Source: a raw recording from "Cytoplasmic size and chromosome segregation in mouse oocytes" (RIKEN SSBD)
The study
The authors ask whether the large cytoplasm of oocytes affects meiotic chromosome segregation. They halve or double the cytoplasm of mouse oocytes and film these alongside controls in meiosis I.

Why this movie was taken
It is one of many recordings made to compare oocytes of different cytoplasmic size. Whether this oocyte is halved, doubled or a control was not recorded, nor was the stage at the first frame. Left panel: confocal fluorescence, a maximum projection of 11 planes 4 µm apart, so depth is lost. The archive names no markers: green (EGFP channel) is probably spindle microtubules and magenta (mCherry channel) probably chromosomes, both inferred. Right panel: transmitted light, middle plane only. 200 frames, about 5.04 min apart, 0 to 1003 min; 20 frames are missing and black. 0.119 µm per pixel, field 53 µm, so the whole oocyte may not be in view. Jumps of the whole field are probably the microscope re-centring. Images are smoothed, gamma 0.8, with fixed contrast per channel; bleaching is uncorrected. The recording was not selected for what it shows and may be uneventful.

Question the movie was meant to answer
How do the spindle and chromosomes behave over time in meiosis I, and does this vary with cytoplasmic size? This movie alone cannot answer the comparison.

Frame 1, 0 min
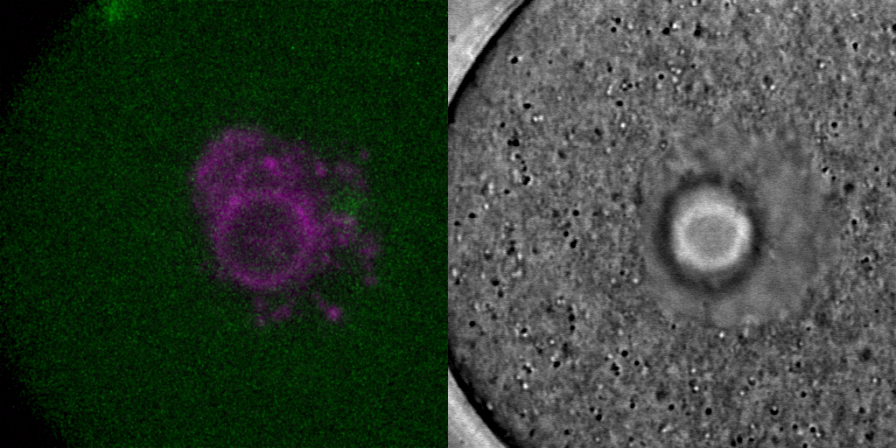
This mouse oocyte is still in prophase I arrest or just leaving it, with its large nucleus, the germinal vesicle, apparently not yet dismantled. In transmitted light the germinal vesicle is a smooth, granule-free area about 20 µm across in granular cytoplasm, and it still holds a prominent nucleolus. The probable chromosome marker rings that nucleolus, with further strands and clumps spread through the nuclear region, so the chromatin has not yet condensed into separate bivalents. The nuclear edge is soft, so imminent breakdown cannot be excluded.

The probable microtubule marker is mostly diffuse, and no spindle exists. A faint patch overlapping the nuclear region may be a microtubule-organizing centre on the envelope, although the projection hides its depth. A brighter spot near the cell edge could be a cortical one.

In mouse oocytes generally, meiotic resumption breaks down the envelope and condenses the chromosomes. Lacking centrioles, the cell builds its spindle from many organizing centres, aligns the bivalents over several hours, moves the spindle to the cortex and expels half the homologues in a small polar body. The study asks whether cytoplasmic volume alters spindle assembly and the accuracy of segregation. This oocyte's size class is unknown, so it can show only one such course.

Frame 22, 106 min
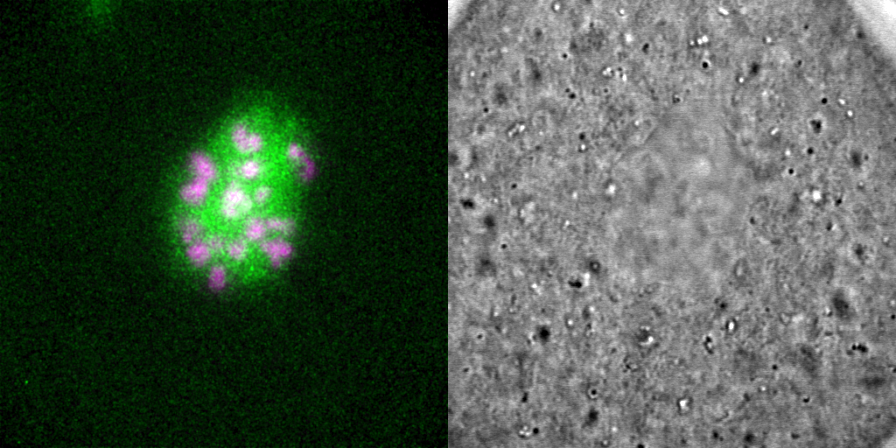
The oocyte has resumed meiosis and is now assembling its spindle around condensed chromosomes. The germinal vesicle was still intact at 55 min, with its large nucleolus and clear zone, so the early breakdown left open at 0 min had not begun. By 60 min the nucleolus had shrunk to a small remnant and the chromatin was drawing together; by 71 min the nucleolus was gone and the chromatin lay in compact, brighter clumps, placing breakdown between 55 and 71 min. In mouse oocytes generally, CDK1–cyclin B drives both steps.

Microtubules lagged behind: the probable marker showed little at 71 min, a faint patch among the chromosomes by 76 min, a dense mass by 91 min, and a brighter, larger one now, about 15 by 24 µm. Chromatin-derived RanGTP and microtubule-organizing centres probably drive this growth. The mass has no clear poles. The chromosomes have separated into distinct bodies, probably bivalents, scattered over and through it with no metaphase plate, although the projection hides their depth. A granule-poor zone remains there in transmitted light, consistent with the mass excluding organelles. The bright spot near the cell edge persists apart from the spindle.

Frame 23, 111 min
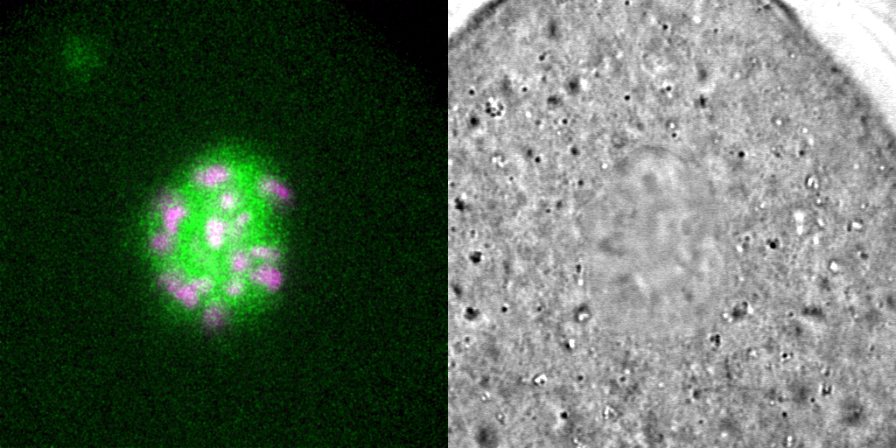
The oocyte is still packing microtubules into its young spindle, which is becoming a ball rather than a bipolar structure. The probable microtubule marker is denser among the chromosomes, and the mass has gone from an elongated outline to a rounder one, about 17 by 22 µm, with no poles yet. In mouse oocytes generally, such a ball forms before its organizing centres sort into two poles.

The probable bivalents have shifted slightly within it, many now near its margin. Microtubule forces are probably pushing them outward, but those seen over the middle may lie on its upper or lower face, so the projection cannot show whether they coat the ball. No plate has formed.

The spindle is not migrating: most of its displacement is shared by the cytoplasmic granules, cell edge and peripheral spot, which suggests re-centring. In transmitted light, the organelle-poor zone has a clearer, rounded upper border, although a focus shift could contribute.

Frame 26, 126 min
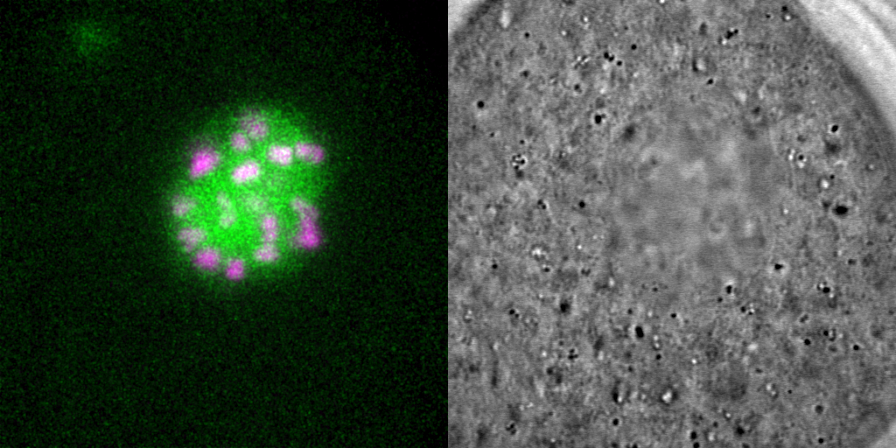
The oocyte is still in early prometaphase: the spindle remains an apolar ball while its chromosomes rearrange, but the whole ball is now moving off-centre toward the cortex. The probable microtubule marker fills a rounder mass, about 19 by 22 µm, with no clear gain in brightness, so over these 15 minutes the spindle changes more in shape and position than in density.

The probable bivalents are easier to tell apart, with many at the projected margin and others still over the middle. They changed places noticeably between 121 and 126 min, including those over the middle, which suggests motors and growing microtubules are still moving them. In mouse oocytes generally, bivalents spread over the ball's surface, then gather into an equatorial belt as it elongates; no belt or plate is visible here.

The ball's centre has come from about 28–29 µm to about 21 µm from the nearest visible cell edge since 111 min, and its offset from the cell centre has roughly doubled, to about 11 µm. The peripheral spot keeps its place on the cell outline meanwhile, so simple rolling fits poorly and real displacement is more likely, although movement in depth is hidden. What drives it, perhaps cytoplasmic actin, is not reported.

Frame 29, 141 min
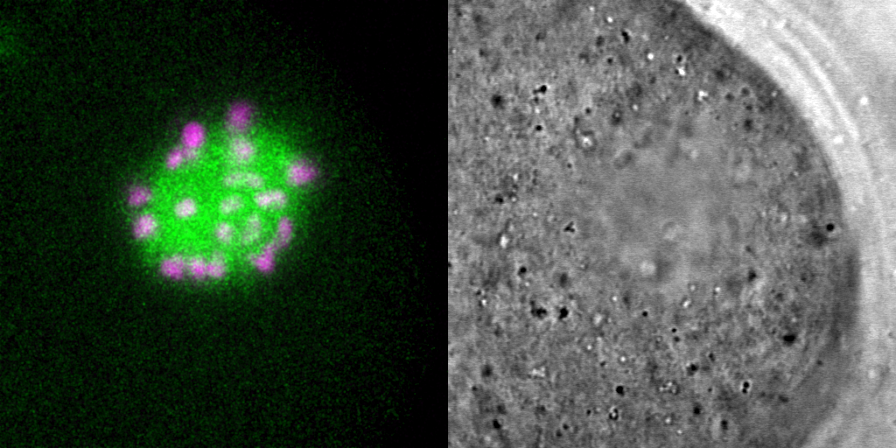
The oocyte has carried its spindle, still an apolar ball, farther toward the cortex, while more of its bivalents now reach or extend past the ball's surface. The microtubule mass stays about 19–20 µm across, with no sustained gain in brightness. The probable bivalents now span about 22 by 21 µm, up from about 18 by 20 µm, and several overhang the microtubule margin. Outward pushing, probably by chromokinesins and growing microtubules, would explain this, and it strengthens the earlier idea of peripheral sorting. Rotation of the ball could also carry bivalents into profile, and those over the middle remain ambiguous in depth.

Neighbours keep shuffling, but many can be followed from 136 to 141 min, so the rearrangement is gradual. No belt, plate or poles have formed.

The ball's centre now lies about 32 µm from the peripheral spot, against 27, and about 19 µm from the nearest cell edge, against 21. Its offset from the cell centre has grown at every frame since 121 min, to about 15 µm, at roughly 0.3 µm per minute, and the spot again holds its place on the outline. This steady course favours real displacement over rolling. It is early: in other mouse oocytes the spindle migrates about 4–7 h after breakdown, once bipolar (PMC6168559), whereas this ball moves within 1.5 h and has no poles.

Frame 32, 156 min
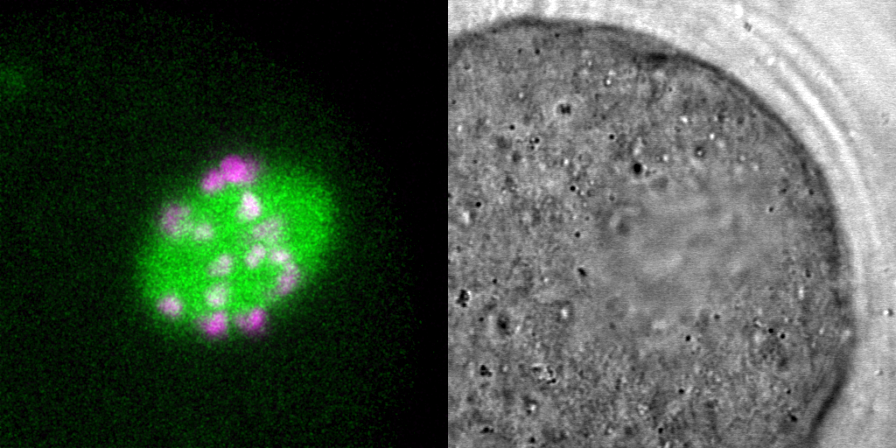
The oocyte is starting to give its spindle an axis: the microtubule ball has stretched into a blunt ovoid, and its bivalents are leaving one end and gathering across the middle. The probable microtubule marker now spans about 25 by 18 µm, from 19–20 µm across. Most of this change had occurred by 151 min, with no clear gain in brightness, suggesting rearrangement of existing microtubules more than massive new assembly. In mouse oocytes generally, kinesin-5 sliding and sorting of organizing centres drive this elongation.

The end nearer the cortex is now free of bivalents, and the opposite end is sparsely occupied. The rest form a loose, oblique band overhanging both flanks, consistent with an early equatorial belt. Several remain off it, so this is not a metaphase plate, and neither end has focused into a pole. Rotation could exaggerate the elongation.

The ovoid's centre holds about 32–33 µm from the peripheral spot and 18–19 µm from the nearest visible cortex, so the shift toward the cortex has paused as bipolarization begins.

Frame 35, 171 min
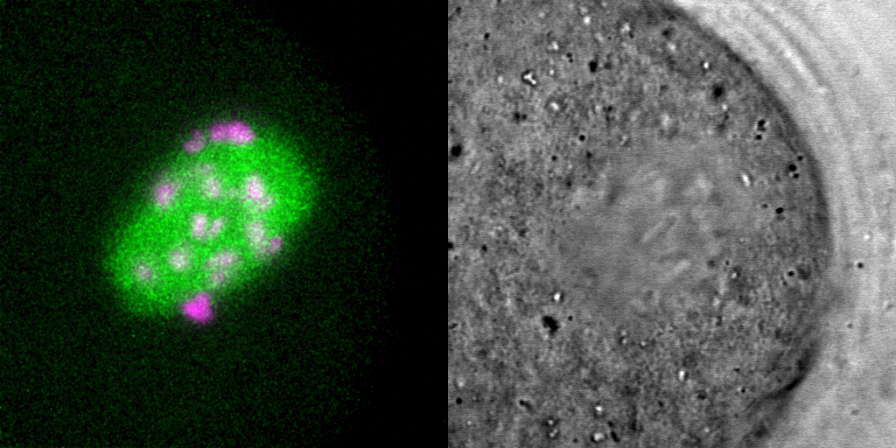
The oocyte is lengthening its spindle, so the axis that appeared by 156 min is holding, but its chromosomes have not yet congressed. The probable microtubule marker now spans about 28 by 18 µm, from 25 by 18 µm, at similar brightness. This favours continued sliding and sorting of existing microtubules, probably by kinesin-5, although rotation could add to the apparent length. Both ends remain broad, with no focused poles.

The probable bivalents looked more tightly banded at 161 min, then spread along the axis again by 166 min. The early belt is therefore looser and less stable than the last note implied. The cortex-facing end stays free, while one bivalent still sits near the opposite end and groups overhang both flanks. Some bodies over the middle look elongated along the axis at 166 min, and transmitted light now shows similarly oriented streaks in the organelle-poor zone. Bivalents beginning to orient towards the two ends would fit, but stable attachment cannot be judged.

The spindle centre remains about 18–20 µm from the nearest visible cortex, so the earlier approach has not resumed.

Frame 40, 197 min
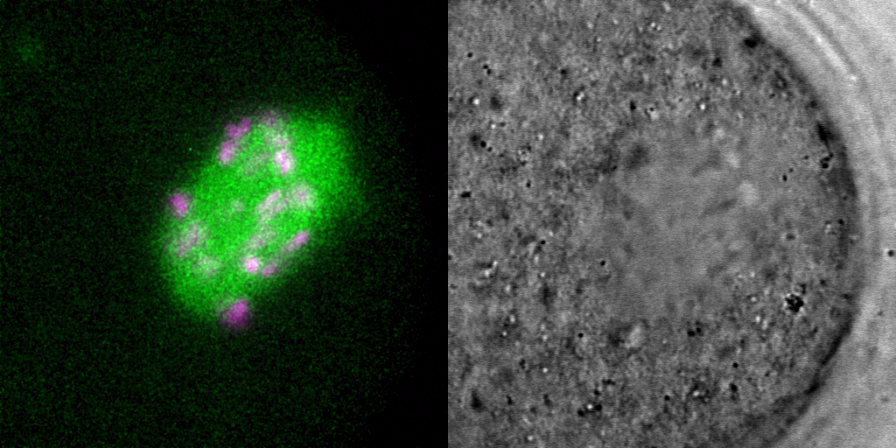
The oocyte remains in prometaphase, keeping its spindle axis while its bivalents begin to stretch along it without congressing. At least one probable bivalent stays drawn out parallel to the axis from 181 to 197 min, and several neighbours are elongated that way by the end. This strengthens the idea of early bi-orientation, with homologous kinetochores probably pulled toward opposite ends. Stable attachment remains unproven, since overlapping chromosomes can mimic stretching.

Several bivalents lingered near the deeper end until about 192 min, then lay farther from it at 197, but the set still occupies about 17 µm along the axis, as at 171. The microtubule mass, briefly broader at 186, is again about 28 µm long and somewhat narrower, with broad, unfocused ends, so elongation has stalled.

The spindle centre is about 18 µm from the nearest visible cortex, against 19–20 before. That difference is within the frame-to-frame variation, so no further approach is shown.

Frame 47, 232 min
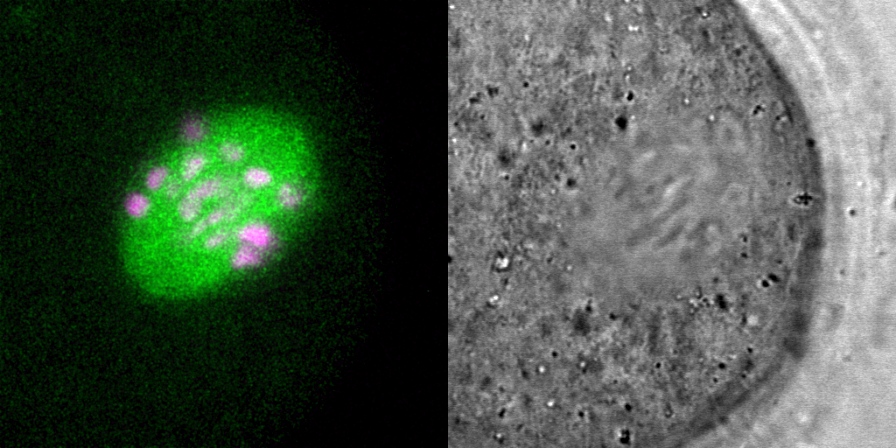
The oocyte is gathering its bivalents toward the spindle equator, a step from early toward late prometaphase. The last probable bivalent at the deeper end moved inward between 207 and 222 min, leaving both ends largely chromosome-free. The set tightened from about 17 µm along the axis to roughly 13–14 µm, with little further tightening by 232 min. A few bivalents still sit off the band and some overhang the flanks, so no compact metaphase plate has formed.

From 222 min, several central bivalents are drawn out parallel to the axis, and transmitted light now shows matching elongated bodies in the organelle-poor zone. This independent view strengthens the case for real stretching, probably by opposing pulls on homologous kinetochores, though correct attachment remains unproven.

The microtubule mass is still about 28–30 µm long, with broad ends. Its axis has tilted by perhaps 15°, possibly from oocyte rolling, while its centre stays about 18 µm from the cortex, so the spindle has come no closer.

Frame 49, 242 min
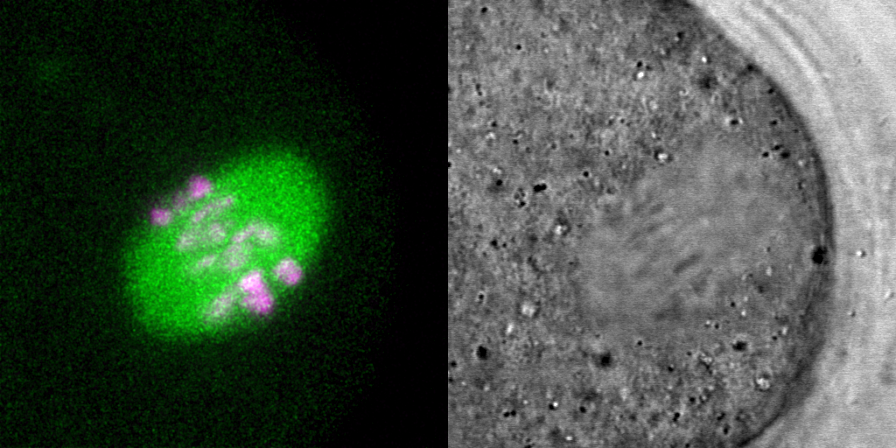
The oocyte is continuing to congress its bivalents, and the equatorial band is tighter though still not a metaphase plate. The centres of the probable bivalents now spread over about 9–10 µm along the spindle axis, against roughly 14 µm at 232 min. Bivalents lying toward the cortex-facing end at 232 min appear to have drawn inward, in keeping with kinetochore pulling and probably chromokinesin pushing, although their shuffling and the projection make individual paths uncertain.

More bivalents over the middle are now drawn out parallel to the axis, one with a hooked end, and transmitted light again shows matching streaks in the organelle-poor zone. Opposing tension on homologues is therefore probably spreading through the set. Compact bodies remain on both flanks; some may be seen from another angle or be less stretched.

The spindle keeps its length of about 28 µm and its broad ends. It stays about 18 µm from the cortex, its shift being largely shared by the cell edge, so there is no further approach.

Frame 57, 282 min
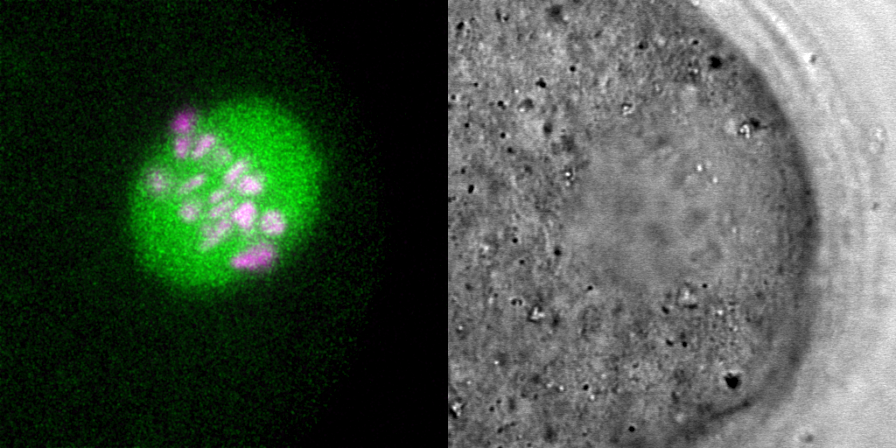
The oocyte is still congressing its bivalents, and their band is now more continuous across the spindle equator, but no compact metaphase plate has formed. The set widened to about 15 µm along the axis at 257 min, with some bodies toward the deeper end, then narrowed to roughly 8 µm now, against 9–10 µm at 242.

The spindle rounded abruptly between 247 and 257 min, from about 28 µm long to roughly 24 by 21 µm, and has stayed so. Tilting of its axis out of the image plane would shorten it and spread the band; the greater width suggests that some real reshaping may contribute.

Several central bivalents remain stretched along the axis, consistent with homologues under opposing pulls. Probably one bivalent has protruded beyond the flank since 257 min, near the equatorial level; now other bodies adjoin it, so it does not look lost to a pole.

The spindle centre lies about 16–17 µm from the cortex, too small a change to show migration.

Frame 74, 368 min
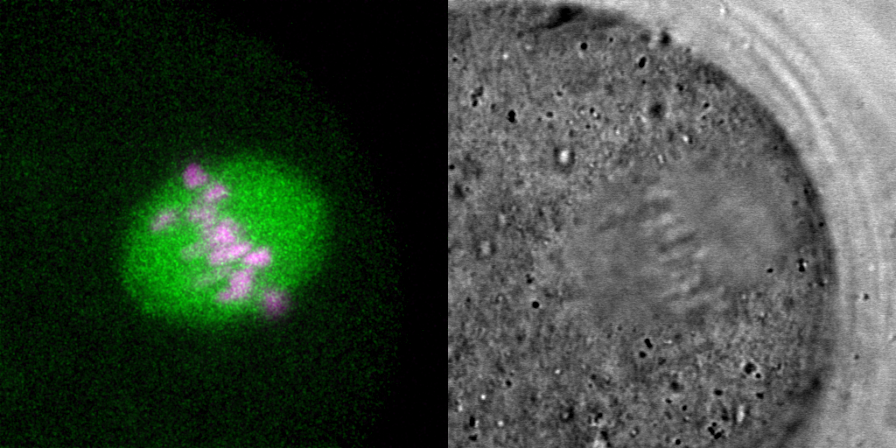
The oocyte is bringing its bivalents close to a metaphase plate, about five hours after germinal vesicle breakdown, after nearly losing the band at the start of this interval. Between 282 and 297 min the set came apart to perhaps 14–16 µm along the axis, as the spindle axis swung by about 20–30° and its outline grew longer and narrower. Tilt may have contributed, but the spindle looked more side-on, so real scattering of bivalents is likely too. The band re-formed by 318, then tightened further, mainly after 338. Most centres now lie within about 5 µm, but one bivalent remains off the band on the deeper side. At 353 min another lay toward the cortex-facing pole; nothing is left there now, so it probably congressed.

Transmitted light, at a single plane, independently shows a row of short parallel bodies across the spindle. Balanced pulls on homologous kinetochores would produce this order, though correct attachment remains unproven.

Axis and band turned back together by roughly 40° after 297 min; oocyte rolling could explain this. The band now looks nearly edge-on, yet the spindle is only about 25 by 19–20 µm, so real reshaping, not tilt alone, probably shortened it. Its centre is about 18 µm from the cortex, with no net approach.

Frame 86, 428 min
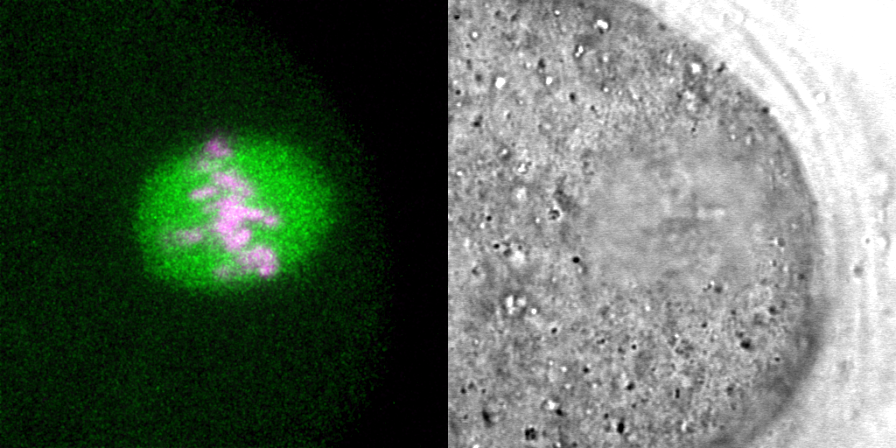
The oocyte remains in late prometaphase or an unsettled metaphase I, about six hours after germinal vesicle breakdown, and has not begun to separate homologues. The band of probable bivalents opened from about 5 µm at 368 min to roughly 8 µm at 398–408, drew into a narrow line at 418, and has loosened again: a faint bivalent now lies about 6 µm off it on the deeper side. The band's tilt also changed back and forth, so rocking of the spindle or oocyte could have exposed the plate obliquely. Real bivalent movement may contribute, and the near-plate order at 368 min was less settled than that note implied.

Several central bivalents stay drawn out along the spindle axis, with matching parallel bodies in transmitted light to 418 min, consistent with sustained opposing pulls. One stays at the spindle flank, level with the band. The spindle assembly checkpoint is probably still restraining anaphase.

The spindle is about 23 by 18 µm, with broad ends. Its centre has been 15–16.5 µm from the cortex since 378 min, against 18 before; rolling could explain this, so a further approach is unproven.

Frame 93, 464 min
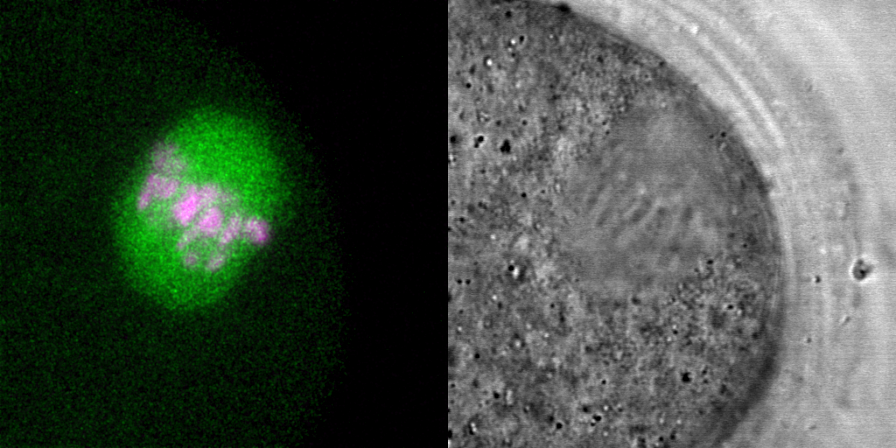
The oocyte is still restraining anaphase about 6.5 hours after germinal vesicle breakdown, holding its bivalents in a near-equatorial band without separating homologues. The faint bivalent on the deeper side moved to the band by 438 min, so it probably congressed. Others have since spread to that side, and two or three small bodies now lie about 5 µm off the band, so no settled plate has formed. Some may be parts of bivalents or only look displaced in projection.

Transmitted light now shows a regular row of short parallel bodies along the spindle axis, supporting sustained opposing pulls on paired homologues, though not proving correct attachment.

The spindle and band have turned together, the spindle axis by about 50° and the band by 30–35°, leaving the axis oblique to the nearest cortex instead of pointing at it. Oocyte rolling or spindle rotation could do this; the changing granule pattern does not separate them. The spindle remains about 25 by 18 µm with broad ends. Its centre is about 15 µm from the cortex, the closest so far, but only 1–2 µm closer than in the previous hour, so a further step of migration remains unproven.

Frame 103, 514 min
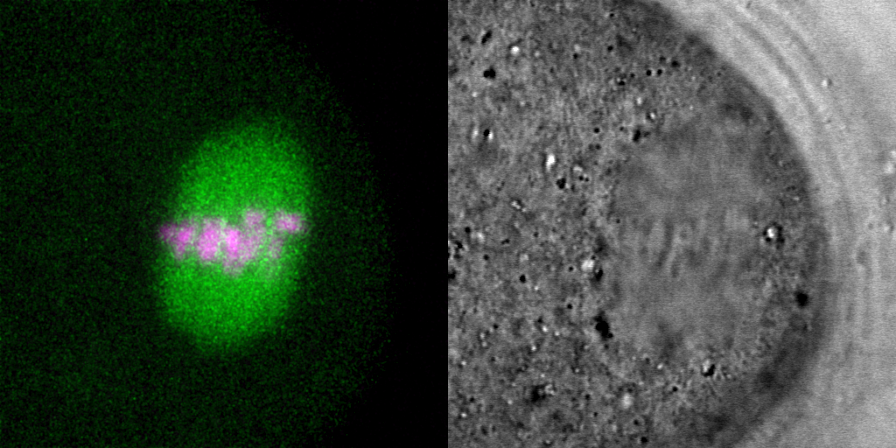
The oocyte has drawn its bivalents into one of their tightest bands so far, close to a metaphase plate, yet has not separated homologues about 7.5 hours after germinal vesicle breakdown. The band first loosened, to about 11 µm along the axis at 489 min, as the spindle looked rounder. Both then reversed, so spindle tilt probably explains part of this spread, with real bivalent movement possible. From 499 min the band closed to centres within about 5 µm. A rod-like bivalent on one flank, still extending off the band at 504, is no longer distinct there, so it probably congressed or rotated out of view.

Short bodies parallel to the axis persist in transmitted light, consistent with continued tension on homologues. The spindle now measures about 28 by 17–18 µm and lies almost parallel to the nearest cortex, as oocyte rolling or spindle rotation could produce. Its centre is 16–17 µm from the cortex, so approach is still not evident. The checkpoint is probably still restraining anaphase; this band has loosened before, so stable alignment remains unproven.

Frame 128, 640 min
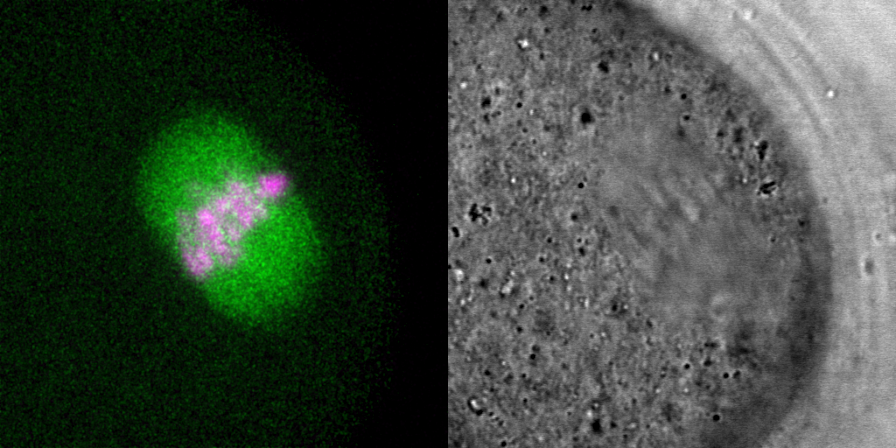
The oocyte is now holding a metaphase I-like plate, and about 9.5 hours after germinal vesicle breakdown it still has not separated its homologues. The band tight at 514 min persisted through 620, which strengthens the case for stable alignment. It looks modestly broader at 640, mainly at its deeper end, but no two chromosome sets have parted; slight tilt or loosening could explain this better than anaphase onset. One compact probable bivalent stays at the cortex-facing flank, level with the plate, so it is peripheral rather than lost to a pole.

Parallel bodies in transmitted light turn with the spindle, consistent with homologues still under opposing pulls. Cohesin probably remains intact, with the checkpoint or incomplete APC/C activation delaying its cleavage.

The spindle keeps its length of about 28 µm and its broad ends. Spindle and plate have turned together by roughly 40°, mostly after 575 min, through spindle rotation or oocyte rolling. The centre remains about 16 µm from the nearest cortex, so it has made no net approach.

